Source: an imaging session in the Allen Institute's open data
# A spout 0.7 millimetres closer brings different licks and different motor cortex cells

A mouse earned water by using one neuron in its motor cortex to pull a spout towards its mouth. Usually the spout stopped after nine small steps. On about a quarter of the rewarded trials it overshot and stopped roughly 0.7 mm closer. The mouse drank for the same time either way, but its first few licks differed, and its cortex differed sharply. One cell fired strongly on all 44 drinks from the farther position and barely at all on the 15 from the nearer one, while other cells shifted the opposite way.

The neuron that moved the spout was far less disciplined. It began bursts about as readily between trials as during them, and when its activity grew, it mostly delayed the next reward. This small patch of cortex thus held a precise account of what was happening at the mouth alongside a control signal that showed little regard for the task.

## The circuit and the task

The cells lay 125 µm deep in primary motor cortex, in upper layer 2/3, of an eight-month-old male mouse. Excitatory neurons in this line carry GCaMP6s, a slow calcium indicator that brightens after spikes. Neurons in this layer combine input from sensory cortex and thalamus and pass it to the deeper cells that project to the brainstem and spinal cord.

The experimenter chose 23 sites, imaged about 19 times a second. Two seemed to repeat other cells, leaving 21. They were followed through five minutes of rest and then 22 minutes of the task. Activity is given in SD, each cell's own standard deviation during the task, measured up from its baseline.

One cell, the conditioned neuron, drove the spout. After a tone, its fluorescence above a fixed threshold advanced the spout in steps of 0.685 mm. The steps followed this cell closely (correlation 0.83, against at most 0.49 for any other), with a delay of about a tenth of a second. If the spout arrived within ten seconds, a lick released water. Until that lick it could keep stepping, hence the overshoots. A variable pause followed, and the next trial could begin only when the conditioned neuron had been quiet for half a second. The spout then withdrew, just ahead of the next tone. The task program scheduled blue light during the pause, but no light-sensitive protein is documented, and no cell responded at that moment after misses. The mouse won 59 of 82 usable trials. Its earlier training is unknown.

## 1. One extra step changes which cells accompany drinking

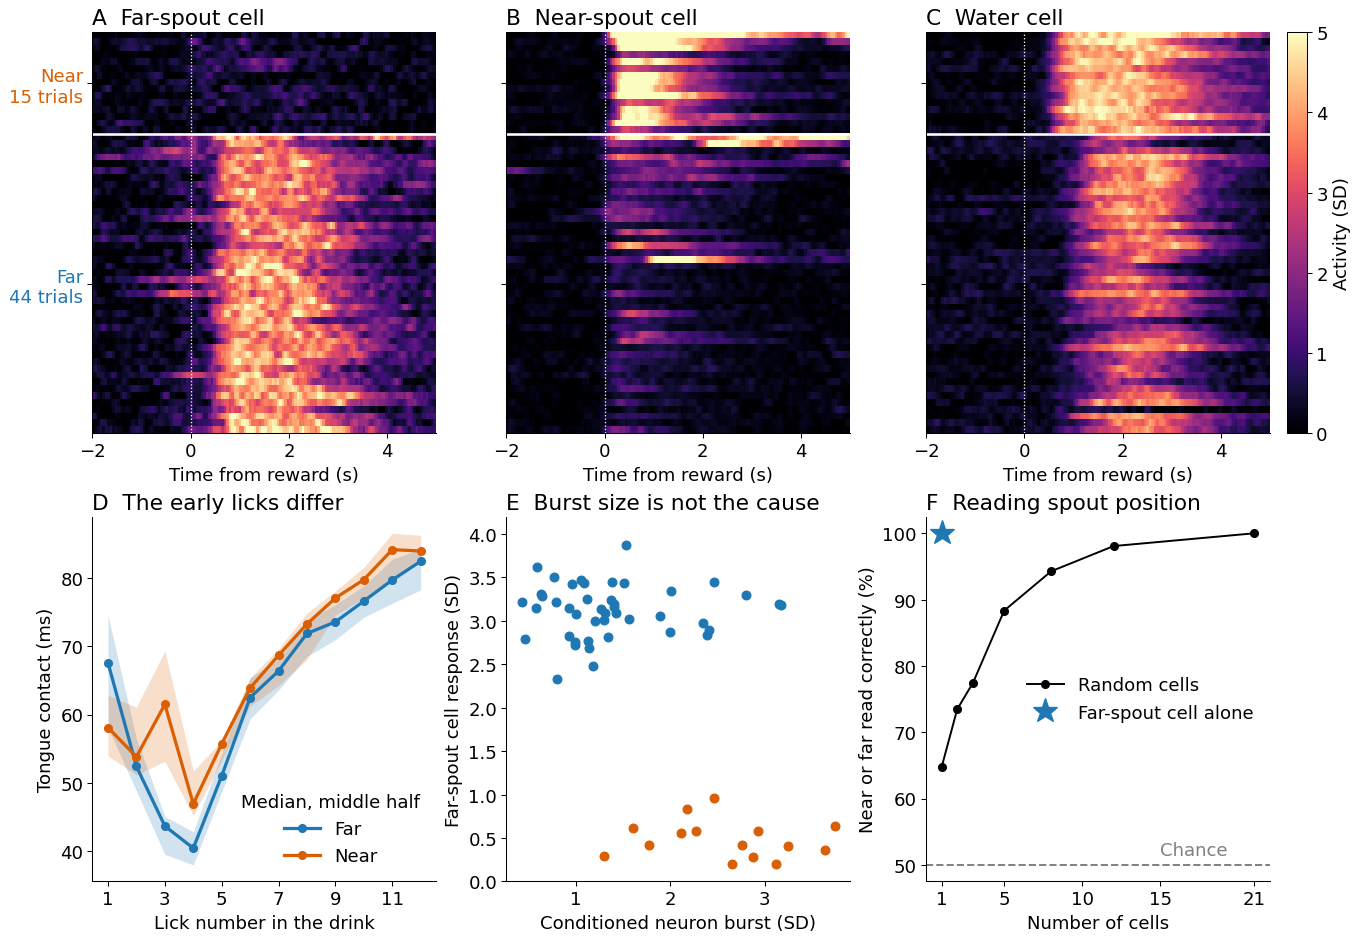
Six cells became strongly active during drinking, and five of them distinguished the two spout positions (each p < 0.001 against shuffled trials, allowing for the number of cells tested).

The clearest, here called the far-spout cell, behaved like a switch (panel A). Over the first 2.5 seconds of drinking it averaged between 2.3 and 3.9 SD on every far trial, and between 0.2 and 0.95 SD on every near trial. No trial fell in the gap. A second cell also preferred the far position, by a factor of 2.2.

Three cells preferred the near position. The near-spout cell responded 3.8 times more strongly there, although it also fired on some far trials (panel B). The other two nearly doubled their responses. One of these, the water cell described below, also started sooner, reaching half its peak 0.7 seconds after a near reward and 1.2 seconds after a far one (panel C).

Whole bouts looked alike, with a median of 16 licks at 7.3 a second on near trials and 17 at 7.1 on far ones. Their openings did not (panel D). The second to fifth contacts lasted 56 milliseconds on near trials and 47 on far ones (p < 0.001), and this measure, picked after the fact, sorted 58 of the 59 trials correctly. The second lick also came sooner on near trials, after 108 milliseconds against 130.

The trials differed in other ways too. Overshoots came from bigger bursts of the conditioned neuron, so a sudden, surprising arrival might have been the real cause. Yet the ten far trials with the biggest bursts matched the near trials in burst size, and the far-spout cell gave its full response on all ten (panel E). Licking ahead of the reward was commoner on far trials, 22 of 44 against 2 of 15, but the cell responded about equally with and without it. The brain's depth differed by under a micrometre between the two kinds of drink, and those positions overlapped widely while the cell's responses did not overlap at all. A shared background glow could not push cells in opposite directions.

Other work suggests why the cortical pattern can change while the rhythm barely does. A brainstem circuit sets the rhythm of licking (discussed by Bina and colleagues, Journal of Physiology, 2025). Tongue regions of motor cortex encode the direction of licks (Mayrhofer and colleagues, Neuron, 2019) and are needed for corrections when the tongue misses its target (Bollu and colleagues, Nature, 2021). The probable explanation here is that the mouse changed the reach of its tongue or the set of its jaw, and these cells followed that change. The altered contacts fit this, but a closer spout could also meet an unchanged tongue for longer, and the cells might report that touch. With only two drinking positions, a true switch cannot be told from steep, continuous tuning.

## 2. A single cell is enough to tell near drinks from far

The far-spout cell alone identified the position on all 59 trials when each was judged by a rule learned from other trials. Two other cells scored 58 and 57. These were the best cells, picked after the fact. With near and far trials weighted equally, so that chance is 50%, a randomly chosen cell averaged 65% correct. Five random cells reached 88%, eight reached 94% and twelve reached 98% (panel F above). A larger group probably helps mainly by being more likely to contain one of the few excellent cells.

The distinction formed quickly. Just before the reward, the 20 cells other than the conditioned neuron gave 76% accuracy, so the manner of the approach had already left some trace. By about half a second after the first rewarded lick, just as the licks themselves had diverged, they were perfect. They still gave 93% at four seconds, after licking had usually stopped. Some of that is the indicator fading slowly, but three further cells carried their own position preferences in this later period, while the spout remained at the mouth.

The preference was also stable. A boundary drawn for the far-spout cell from the first 30 rewards classified all of the remaining 29 correctly. Both positions earned the same water, so the sensitivity probably belongs to the ordinary machinery for guiding the mouth.

## 3. Drinking recruits cells in sequence and quiets others

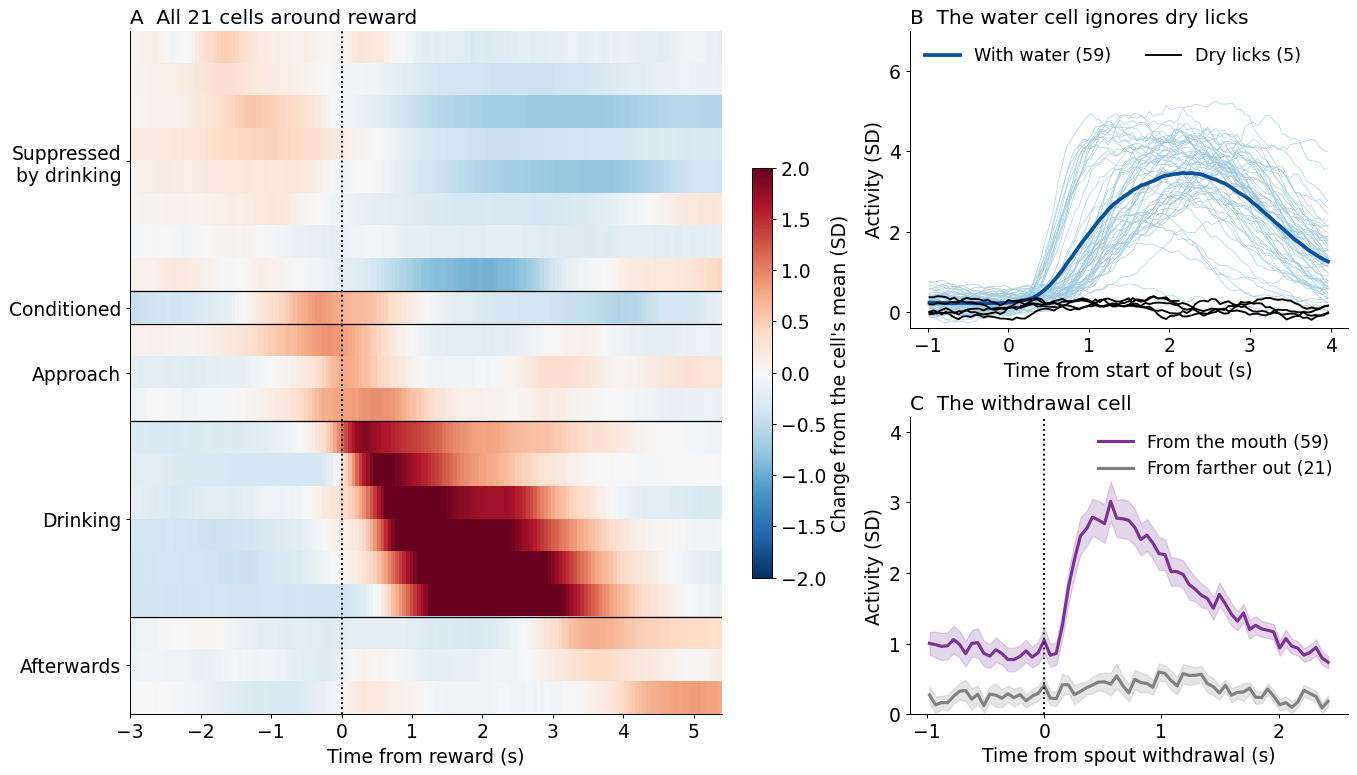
Seventeen of the 21 cells changed their activity around reward by more than time-shifted copies of their own activity did (p < 0.01). On average they did so in order (panel A). Three approach cells reached half their peak between 1.0 and 0.3 seconds before the reward, although each passed 2 SD on only 13 to 23 of the 59 approaches. The six drinking cells followed, at about 0, 0.2, 0.4, 0.5, 0.8 and 1.0 seconds after it. A last few rose as the bout of roughly 2.3 seconds ended. Meanwhile eight cells fell 0.2 to 0.8 SD below their usual level.

The timing held through the session. For the 17 modulated cells, the average time course in the first half of the rewards matched that in the second with a median correlation of 0.94. No drinking cell moved its peak by more than about 0.2 seconds. Strength was less steady, as the three earliest drinking cells lost 28 to 55% of their far-trial response between halves. The order also depended on position. On near trials the water cell, normally last, overtook the second far-preferring cell by almost a second.

The water cell may need water (panel B). It typically peaked at 3.9 SD in rewarded bouts, and stayed below 1 SD in only one. In five bouts of dry licking it reached only about 0.4 SD. Four of these were weak tests, being short and made with the spout a step farther out. In the fifth, the spout arrived just too late and the mouse licked it 13 times for nothing, so the name rests mainly on that bout. The cell's delay would fit a tie to fluid in the mouth or to swallowing. Its earlier rise on near trials might then mean that water is collected faster from a closer spout, which is a guess.

Dry licks also qualify the first finding. The far-spout cell responded to them only moderately, peaking at 1.3 to 2.7 SD, whether the spout was at the far position or a step beyond it. Distance alone therefore does not set its activity. It seems to favour sustained drinking at a distance.

The likely source of the sequence is the act itself, as reaching, contact, lapping and swallowing each engage different cells. Local inhibition could quiet the rest, or the mouse may simply stop other movements while it drinks.

## 4. The strongest response at trial start is to the spout leaving

One cell rose sharply at the start of trials and could easily be taken for a cell that hears the tone. However, the tone came on every trial, and the cell's response depended on where the spout had been left (panel C above).

When the spout withdrew from the mouth, the cell rose by more than 1 SD on 37 of 59 trials, starting about 0.15 seconds after the withdrawal began. When the spout withdrew from farther out, following a miss, it did so on 1 of 21. The response did not weaken across the session.

Withdrawal from the mouth nearly always followed a reward, so the cell might have reflected recent success. One trial argues against that. The spout had arrived too late to earn water, and its withdrawal still evoked a large response of 4.5 SD. The cell was also more active after near drinks than far ones while the spout stayed in place. Touch from the lips or whiskers, relayed through somatosensory cortex, is a likely cause. A quick facial movement provoked by the departing spout would look the same.

## 5. The conditioned neuron wins without better timing

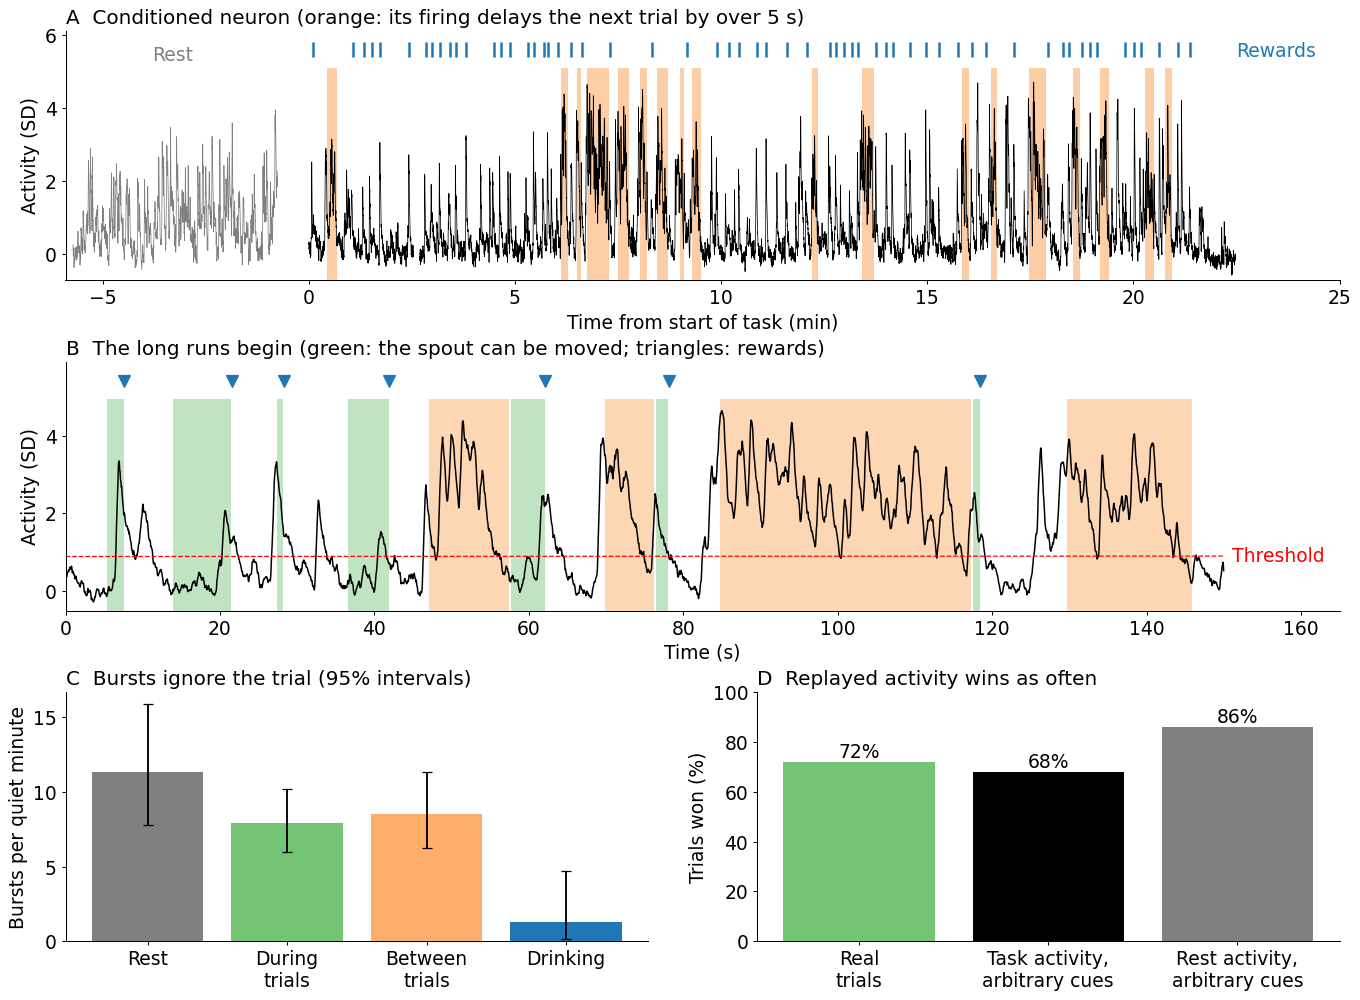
In a study of this task, mice typically raised their success rate within tens of trials as the conditioned neuron became more active (Daie and colleagues, bioRxiv preprint, 2026). This session did not follow that course. Success in its four quarters was 70%, 76%, 71% and 70%. The spout took a median of 4.6 seconds to arrive, with no trend, and the neuron's activity in the last second before reward did not grow significantly.

Nor did the neuron save its bursts for the times when they counted. Once it had fallen quiet, it began a new burst 7.9 times a minute during trials and 8.5 times a minute between them. At rest the figure was 11.3 (panel C). It rose slightly at trial start, by 0.2 SD, but some rebound is expected because trials began only when it was quiet. Drinking was the one thing that clearly governed it, cutting new bursts to 1.3 a minute.

A model of the spout, tuned so that it reproduced 80 of the 82 real outcomes, shows what untimed activity would have earned (panel D). The neuron's task activity won 68% of trials started at arbitrary quiet moments, close to the real 72%. Its resting activity, recorded before the task began, won 86%, and still won at least 84% when its slightly brighter baseline was allowed for. Rest supplies only about 20 trials' worth of activity, so it was not necessarily better. It was evidently sufficient.

A respectable success rate here therefore gives no evidence of deliberate control. That is probably partly by design. Daie and colleagues chose active cells with weak responses to trial start, and set the threshold at the median resting level. This neuron spent 45% of rest above its threshold, which may have left little pressure to change.

## 6. When the neuron becomes more active, it holds up the task

Something did change, about six minutes in. The conditioned neuron began to fire in long runs of repeated bursts between trials (panels A and B above). Because a new trial required silence, these runs locked the mouse out of its next reward, once for 32 seconds.

Delays of over five seconds followed 1 of the first 27 trials and 17 of the next 56, although this dividing point was chosen by eye. Altogether the neuron's activity added 263 seconds of waiting, a fifth of the session. The mouse touched the spout only twice during the long delays, so they were not extra drinking.

After the six-minute mark the neuron's average output above threshold was 2.8 times higher, and its mean activity had risen more than that of any other cell. Its burst rate between trials doubled, from 4.7 to 10.2 a minute, while the rate within trials stayed near 8. Rewards fell from 3.2 to 2.4 a minute. Across the session, 78% of its output above threshold came between trials. The rules inflate that share, since activity ends a trial but prolongs a pause.

Daie and colleagues also found that growing activity lengthened the pauses, but there it came with better performance. Here only the cost appeared. Reward may have strengthened whatever drives this cell without attaching that drive to the tone. Against this, the neuron's later output was only about 1.2 times its resting level. It may simply have been subdued early in the task and then recovered.

## 7. The cells of the mouth are nearly silent at rest

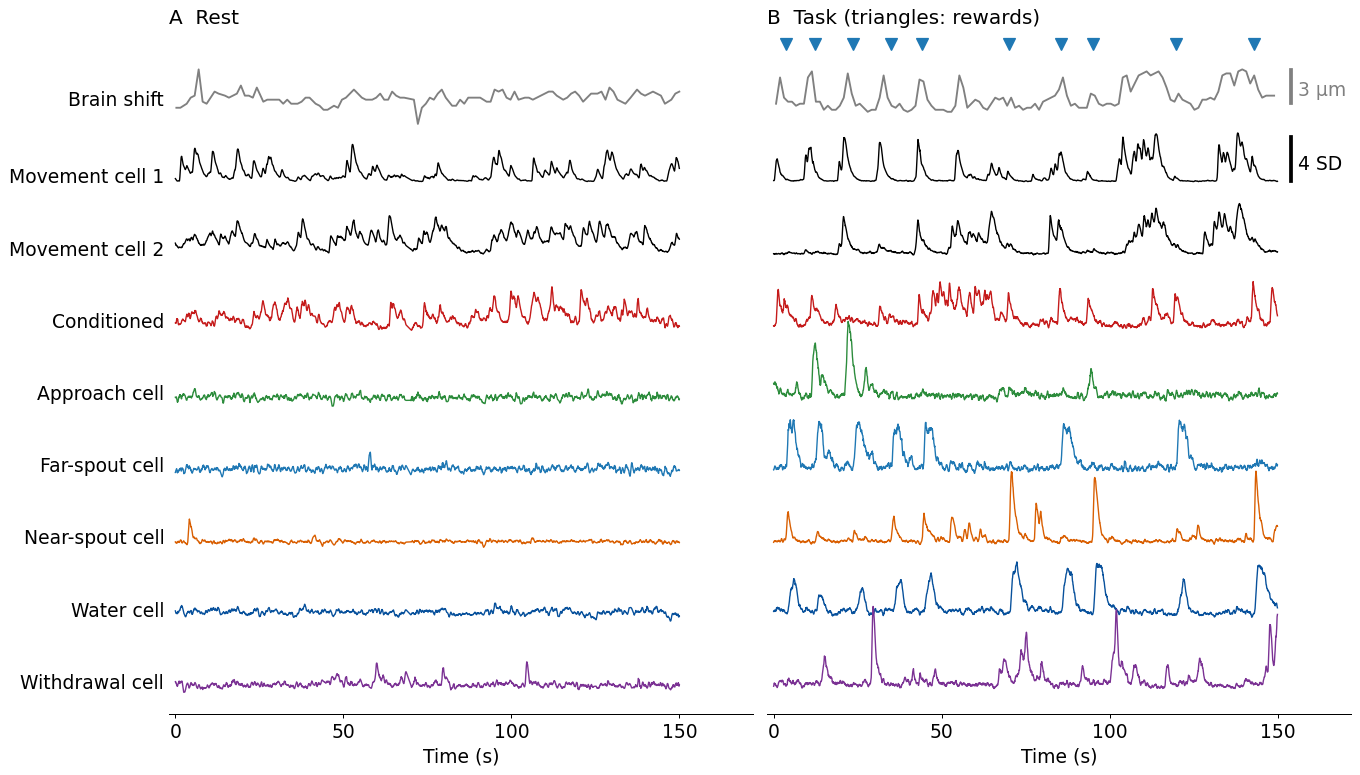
Rest, without trials or water, split the cells in two. Eleven were strongly active, above 2 SD, for 5 to 10% of the task but no more than 0.3% of the rest period. They included all six drinking cells, two approach cells and the withdrawal cell. The drinking pattern did not visibly rehearse itself, although isolated spikes could have gone unseen. With half the cells this quiet, which pairs fluctuated together at rest only weakly predicted which did so in the task (correlation 0.27).

The other ten cells were active in both settings. They included the conditioned neuron and seven of the eight cells that drinking suppressed. Two of them tracked small shifts of the brain in depth, with correlations of 0.78 and 0.56 in strength during the task. Such shifts usually accompany body movement, hence the tentative name movement cells. The first brightened about tenfold, with the fast rise and slow decay of a calcium signal, which a shift of two or three micrometres is unlikely to produce.

The conditioned neuron was loosely tied to this pair. Its rises coincided with theirs both in the task and at rest (correlations 0.20 to 0.28, against at most 0.11 by chance), and both cells were more active during its long runs. That link therefore existed before the task began. Yet brain motion accounted for only a tenth of the neuron's variance, and the movement cells were no less active on missed trials than on successful ones. Fidgeting may have supplied some of its drive, but did not seem to decide the outcome.

## What the session suggests

These cells appear to divide between two modes of behaviour. One group waits almost silently for the spout and then follows its approach, the licking that goes with each position, perhaps the water, and its departure. Another is active during rest and waiting, probably with movements of the body, and subsides while the mouse drinks. The conditioned neuron resembled the second group.

This is one session in one mouse, with hand-picked cells, so the fractions are not a census of layer 2/3. Tongue movement is known only from spout contacts, and the spout's position is inferred from its steps. The firmest result is also a caution about what a reward response means. The far-spout cell would ordinarily be described as responding on three rewards out of four. Once 0.7 mm of spout position was taken into account, it was consistent on every one.

